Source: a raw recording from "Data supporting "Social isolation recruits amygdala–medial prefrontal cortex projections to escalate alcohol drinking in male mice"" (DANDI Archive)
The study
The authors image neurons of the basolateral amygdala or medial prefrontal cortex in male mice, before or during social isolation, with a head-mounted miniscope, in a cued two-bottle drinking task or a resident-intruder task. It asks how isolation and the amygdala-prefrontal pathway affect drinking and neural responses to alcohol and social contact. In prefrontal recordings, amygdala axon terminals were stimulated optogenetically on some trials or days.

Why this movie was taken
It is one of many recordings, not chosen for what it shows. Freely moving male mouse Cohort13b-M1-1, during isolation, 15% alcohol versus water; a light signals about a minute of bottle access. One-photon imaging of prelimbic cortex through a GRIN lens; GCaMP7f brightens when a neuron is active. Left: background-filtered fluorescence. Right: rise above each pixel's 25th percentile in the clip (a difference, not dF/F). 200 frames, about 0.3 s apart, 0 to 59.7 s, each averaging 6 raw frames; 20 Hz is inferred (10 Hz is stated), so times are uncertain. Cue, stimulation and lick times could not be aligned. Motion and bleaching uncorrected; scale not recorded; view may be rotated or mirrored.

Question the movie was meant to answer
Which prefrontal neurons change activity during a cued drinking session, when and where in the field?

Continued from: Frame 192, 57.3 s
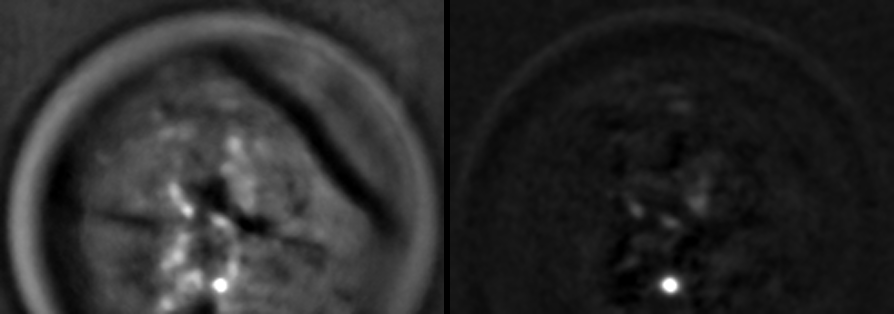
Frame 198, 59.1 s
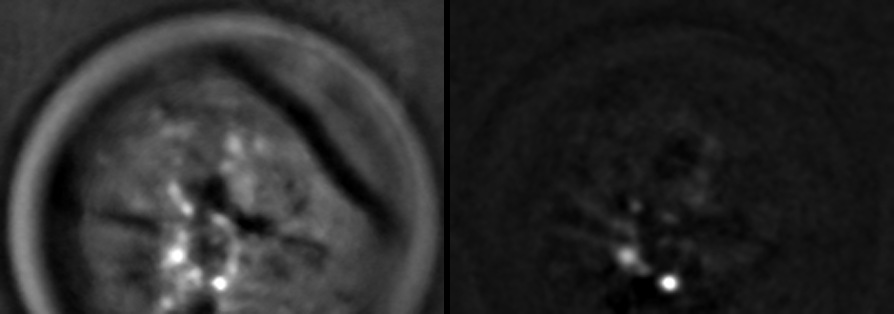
A further prelimbic neuron, in the bright cluster across from the still-active cell at the cropped edge, begins a strong burst. Its GCaMP7f signal is near baseline at 58.5 s, clear by 58.8 s and brighter at 59.1 s. This steep, compact gain fits a fresh run of spikes, with little tissue shift to explain it. Diffuse haze rises beside it from about 57.9 s, and faint streaks fan out from the cell as it brightens. These are probably its dendrites or nearby neuropil, although vessel edges run close by. It lies about a cell's width from both the third neuron and the lower cell that fired at 31.2 s, so it is probably a different neuron, weakly raised before only in the uncertain brightening at 39.6 s.

The neuron near the cropped edge is about seven seconds into its bout. Its centre is still clipped at full brightness, but its bright footprint has shrunk since about 57.6 s, so its firing is probably easing. The source toward the dark band and the spots around the branch point fade meanwhile, which keeps the shared-input idea I raised for the streak open. Many dark patches vanish with the rim outline by 57.9 s, supporting movement as their cause.

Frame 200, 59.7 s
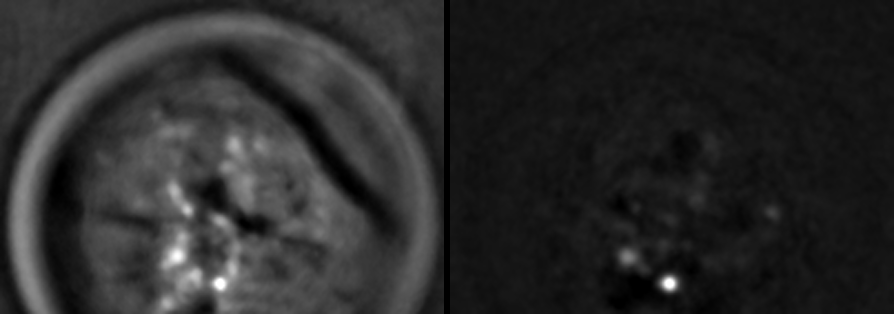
The prelimbic neuron in the bright cluster has already passed its peak, so its burst was brief, while the neuron near the cropped edge remains strongly raised. The cluster cell's GCaMP7f signal dims at 59.4 s and again by 59.7 s, losing about a third within 0.6 s of its brightest frame, which fits spiking that stopped or slowed sharply and calcium being cleared. The cell near the cropped edge is still clipped at its centre, but its bright footprint keeps shrinking, so its calcium is slowly falling even as it outshines every other cell.

The streaks beside the cluster cell vanish by 59.4 s, well before the cell itself fades. Since they lie close to a vessel, slight movement now seems likelier than the dendrites I suggested.

Farther across the vessels, toward the lower end of the dark band, a small source emerges at 59.4 s and is clearer at 59.7 s, probably another cell beginning modest firing. The recording ends with activity still passing between a few cells, its relation to drinking unknown.

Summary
Prelimbic neurons convert synaptic input into spikes. Spiking admits calcium, which brightens GCaMP7f, so the recording shows smoothed firing history rather than spikes or synaptic inputs themselves. Activity was sparse and passed between cells. At 0 s an elongated source below the vessel branch point led, then faded. From 3.6 s a neuron between the branch point and the broad dark band entered a long bout, returning almost to baseline by 25.8 s. Others overlapped it: a cell at the branch point (5.1 s), one in the bright cluster (8.7 s), one at the cropped edge (11.1 s) and probably two across the vessels (12 to 16 s). After a lull, a cluster cell and the branch-point neuron fired in turn (28.5 to 31.2 s), weaker cells followed (34.5 to 39 s), and the branch-point neuron burst again at 40.2 s. Near-silence at 51 s gave way to a bout near the cropped edge, in a neuron not clearly active before, from 52.2 s to the end. The branch-point neuron fired once more at 55.5 s, and another cluster cell burst briefly at 59.1 s.

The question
Partly answered. The movie shows which sites change and when, but not their relation to drinking. The clearest are the neuron between the branch point and dark band (3.6 to 25.8 s); the branch-point neuron (5.1, 29.1, 40.2 and 55.5 s); three separate cluster cells (8.7 s; 28.5 and 31.2 s; 59.1 s); and two neighbouring cells near the cropped edge, one from 11.1 s and the other from 52.2 s (still bright at 59.7 s). Weak sources at 14.1, 27.9 and 39.6 s are less secure because tissue movement or focus change was evident or possible. Without aligned cue, stimulation or lick times, no cell can be called drinking-responsive. Clipping and blur also prevent reliable rates or cell counts, and all times depend on an inferred frame rate.

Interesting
1. Some bouts were long. The first neuron held near its maximum for about three seconds, to roughly 7.5 s, stayed clipped until 11.7 s, and then needed more than ten further seconds to fade. Persistent firing, for example from recurrent excitation, is possible; slow clearance or calcium buffering could produce the tail. I am fairly sure of the time course, not the cause. Simultaneous electrophysiology and calcium imaging would separate these.

2. One branch-point site fired at least four times, at about 5, 29, 40 and 55.5 s, and was already fading at 0 s, while many neighbours had one main event. The bursts share the same centre, so they probably come from one neuron joining shifting ensembles. Recurrence is secure, single-cell identity fairly so. Motion-corrected source extraction across sessions, with shuffle tests on timing, would test it.

3. Slow fading was general. Clear events here typically took two to three seconds to fall by half, and four other prelimbic recordings from this study gave similar medians of about 1.5 to 2.8 s. In mouse visual cortex, jGCaMP7f halved in roughly 0.1 s after a stimulus ended (PMC10060165). Prolonged or tapering firing, calcium buffering by the indicator, or out-of-focus signal could each contribute; confidence in the slowness is good, in its cause low. Driving known spike trains in these neurons while imaging would show which.

